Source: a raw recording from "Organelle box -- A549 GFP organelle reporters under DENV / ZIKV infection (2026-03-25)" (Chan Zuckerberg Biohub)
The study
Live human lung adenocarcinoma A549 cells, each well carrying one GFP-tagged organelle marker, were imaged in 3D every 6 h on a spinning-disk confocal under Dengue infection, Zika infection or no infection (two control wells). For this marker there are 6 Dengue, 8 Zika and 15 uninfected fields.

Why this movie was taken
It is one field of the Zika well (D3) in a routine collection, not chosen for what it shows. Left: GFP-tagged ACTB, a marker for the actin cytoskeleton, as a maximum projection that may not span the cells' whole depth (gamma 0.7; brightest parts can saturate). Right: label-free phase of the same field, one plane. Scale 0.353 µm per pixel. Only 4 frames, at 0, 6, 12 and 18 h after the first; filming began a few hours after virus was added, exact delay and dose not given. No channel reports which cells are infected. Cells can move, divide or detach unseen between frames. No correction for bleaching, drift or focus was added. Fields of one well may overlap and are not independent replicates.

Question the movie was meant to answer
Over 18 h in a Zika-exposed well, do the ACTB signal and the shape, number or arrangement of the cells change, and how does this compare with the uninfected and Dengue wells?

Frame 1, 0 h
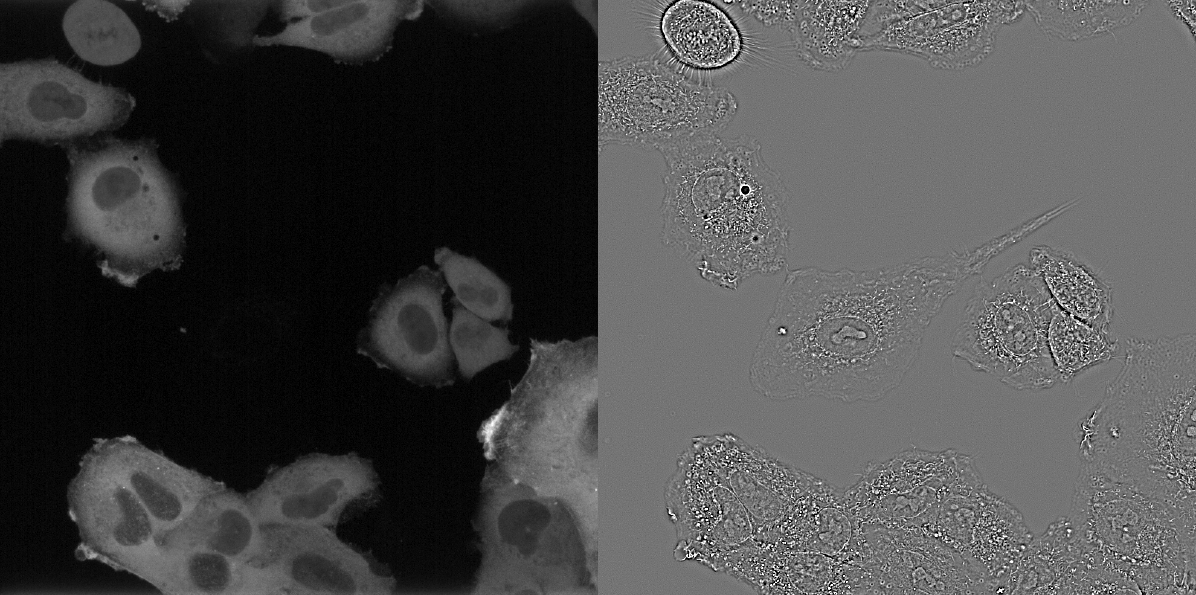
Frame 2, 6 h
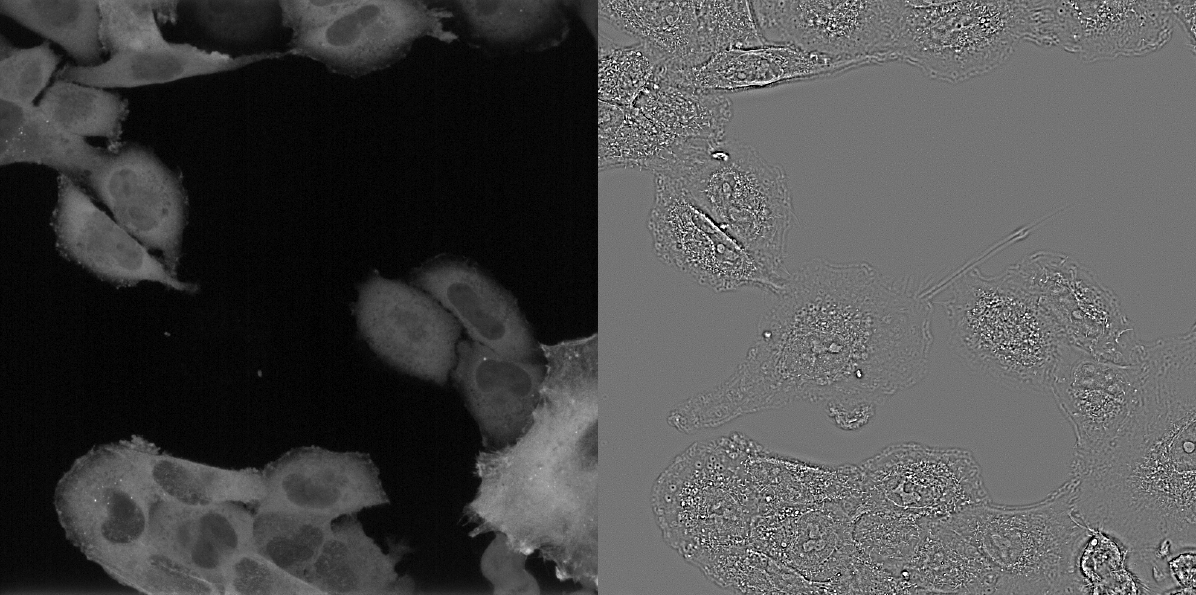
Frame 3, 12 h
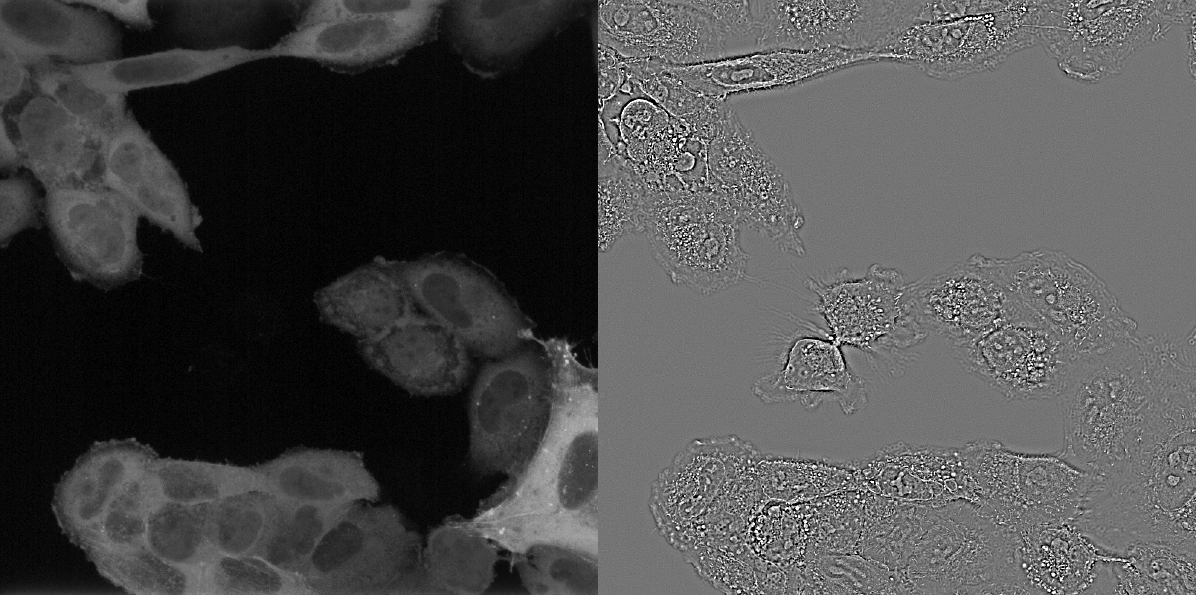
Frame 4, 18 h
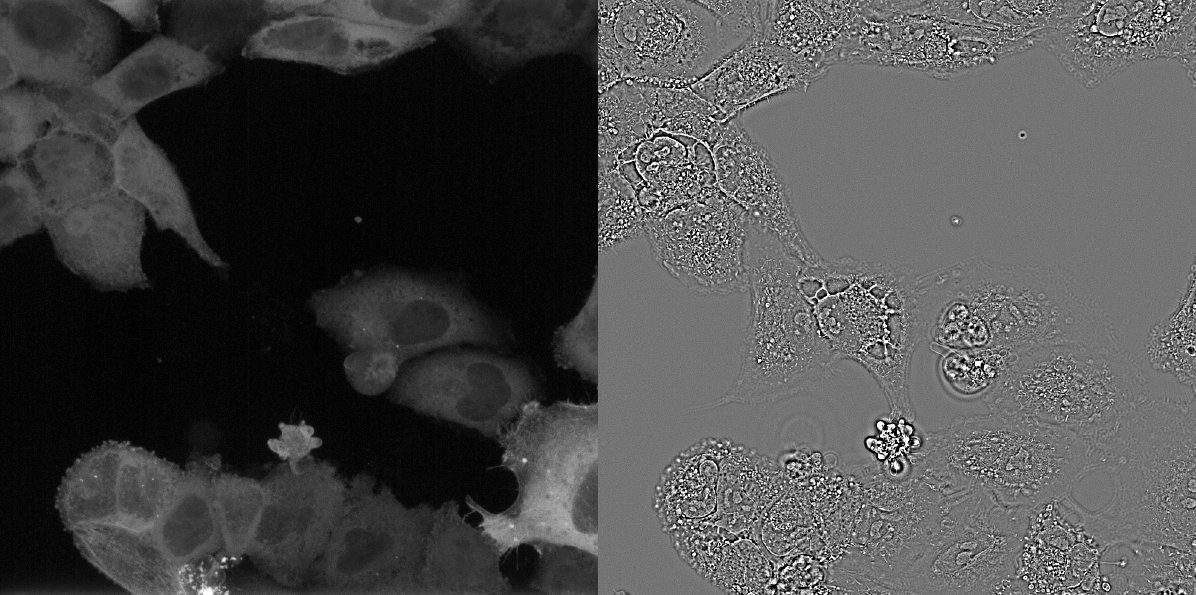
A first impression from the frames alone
Cell thickens, is replaced by two abnormal cells, and both are lost within 6 h. At 6 h the cell has lost its ruffled rim. At 12 h two smaller cells stand in its place, with mottled, ACTB-poor patches inside an ACTB-richer rim. At 18 h both are gone and two compact granular bodies lie nearby, while the other two cluster cells stay spread. Inference: the daughters of one division may have died together, so the fate was set in or before the mother, by infection or a faulty mitosis. Healthy respreading daughters should flatten, as the upper-left pair did. The division itself was not seen.

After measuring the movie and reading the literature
Two likely sister cells probably lost within six hours
In a Zika-exposed well one cell was replaced by two that were probably its daughters, and six hours later both were gone with two shrunken, bubbly bodies beside their old place; three other apparent sister pairs followed in that well stayed, so this is one case and not a rule.

The tests for the larger claim cannot be run: nothing marks infected cells or chromatin, and frames are 6 h apart. Whether these daughters' fate was set in their mother, by virus or faulty mitosis, is untested. The count available speaks against a rule: 1 of 4 apparent sister pairs looked at in the Zika well was lost. The upper-left pair, the GFP-negative pair and a pair in Zika field 1 were still there at 18 h.

What is seen is one event. The left cell of a three-cell cluster is one cell at 6 h and two at 12 h. Their ACTB-GFP sums to 969 units against 999 before. Such sums drifted by about 30% in the same cell over 6 h, so this supports but does not prove that they are sisters; position adds to the case. At 18 h neither is at its place. Two rounded, vacuolated bodies lie there, and the other two cluster cells remain spread.

The lower body has a smooth edge and a collapsed GFP clump. Dividing pairs elsewhere have even GFP and spiny fibres or a chromosome plate, so it is very probably a dying cell. The upper body overlies a neighbour and has no GFP outline of its own, which the maximum projection could hide. The bodies hold much less GFP than the lost cells, and a third, blebbing body appears nearby. That both daughters died is therefore likely, not shown.

The 12 h pair looks more mottled than its neighbours, but similar ACTB-poor patches occur in an upper-left cell that persists. My texture score cannot rank them, since the neighbours' outlines included nuclei. Mottling is not an established mark of doom.

The setting is clearer. At 18 h strongly refractile patches number 14, 8 and 21 in three Zika fields, against 1 and 2 in two uninfected fields and 2 in one Dengue field; all fields had 0 to 4 at 0 h. The measure is not specific to death, and all Zika fields share one well. Amid such loss, two neighbours could die by chance.

Nearest in print, Zika-infected neural progenitors lose progeny after division (PMC5180086). Infected A549 undergo cell-autonomous apoptosis (PMC5850402), and A549 sisters die alike under a toxin (PMC6039982). Against strong early killing, wild-type A549 kept confluency at low dose (PMC7349056).

Verdict: a probable loss of one sister pair amid a late rise of dying-looking cells; a new case of a known kind.

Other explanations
1. Only one sister died (lower body) and the other moved, detached or is hidden; the upper body came from another cell. For: no GFP outline on the upper body. Against: both cells of the GFP-negative pair seen at 12 h still appear present at 18 h, and no unexplained spread GFP cell is seen nearby. About 25-30%.
2. The bodies are a live, newly divided pair. For: compact pairs in Zika field 1 at 6 h and Dengue at 12 h are similar in size. Against: those have even GFP, spiny fibres or chromosome plates; the lower body has a smooth edge, large vacuoles and a collapsed GFP clump. About 7%.
3. Faulty mitosis as the main cause. No chromatin marker; cannot be tested here. About 10-15%.
4. Ordinary culture death, light damage or a well effect. A compact granular body also persists from 6 to 18 h in uninfected field 2_7, so such bodies are not specific to Zika. Against: the opened controls stay low. About 25-30%.
5. The 12 h cells are not sisters. Against: position and roughly conserved GFP. About 15%.
6. Projection or imaging artefact. The GFP projection can hide a body above or below a brighter neighbour and may miss depth: this can explain the missing outline and GFP, and can help hide the 6 h nucleus. It cannot produce two new cells or bodies also seen in single-plane phase. Under 3% for the whole event.

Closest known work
Nearest: PMC5180086 (opened). Zika in human neural progenitors filmed every 10 min with a chromatin marker, 24-72 h after infection; more abnormal mitoses, death of progeny after division, in the Figure 6 caption 'bipolar cell division followed by death in interphase', and complete loss of progeny in the text. Same: progeny lost after division under Zika. Differs: cell type, mitosis seen directly, mock control, at least 500 mitoses per condition. Left as new here: only one unwitnessed example in A549.
PMC5850402 (opened): live Zika-infected A549 with a protease reporter; infected cells visible from about 8-9.5 h and apoptotic more often than uninfected neighbours. Same: cell line, virus, timescale. Differs: sisters not examined in the passages read.
PMC6039982 (opened): single-cell tracking of A549 under a marine toxin; sisters tend to die by the same modality (200 nM: 12 both apoptotic, 11 both necrotic, 2 mixed) and can inherit vacuoles. Differs: toxin, not virus.
PMC7349056 (opened): wild-type A549 at low Zika dose keep confluency for 6 days; without RIG-I they undergo apoptosis with shrinkage and blebbing. It weighs against assuming strong early killing at low dose; the dose here is unknown.
PMC9555206 and PMC7697661 (abstracts only): vacuoles and death in Zika-infected neural progenitors.

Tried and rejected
Texture score for mottling: not usable as drawn, because nuclei and bright dots lie inside the neighbours' outlines; I had first read it as showing the mottling was ordinary, and withdraw that use. A count of refractile patches at SD >32 merged whole colonies; raised to 68. Phase correlation gave shifts that disagreed between channels and was not used; stability was judged from fixed neighbours. Assigning the blebbing body to a daughter from GFP amount: its sum (367) is closer to a daughter's than the lower body's (233), but it touches the lower colony; not settled. GFP-negative cells as the source of both bodies: rejected, since the lower body is GFP-positive.

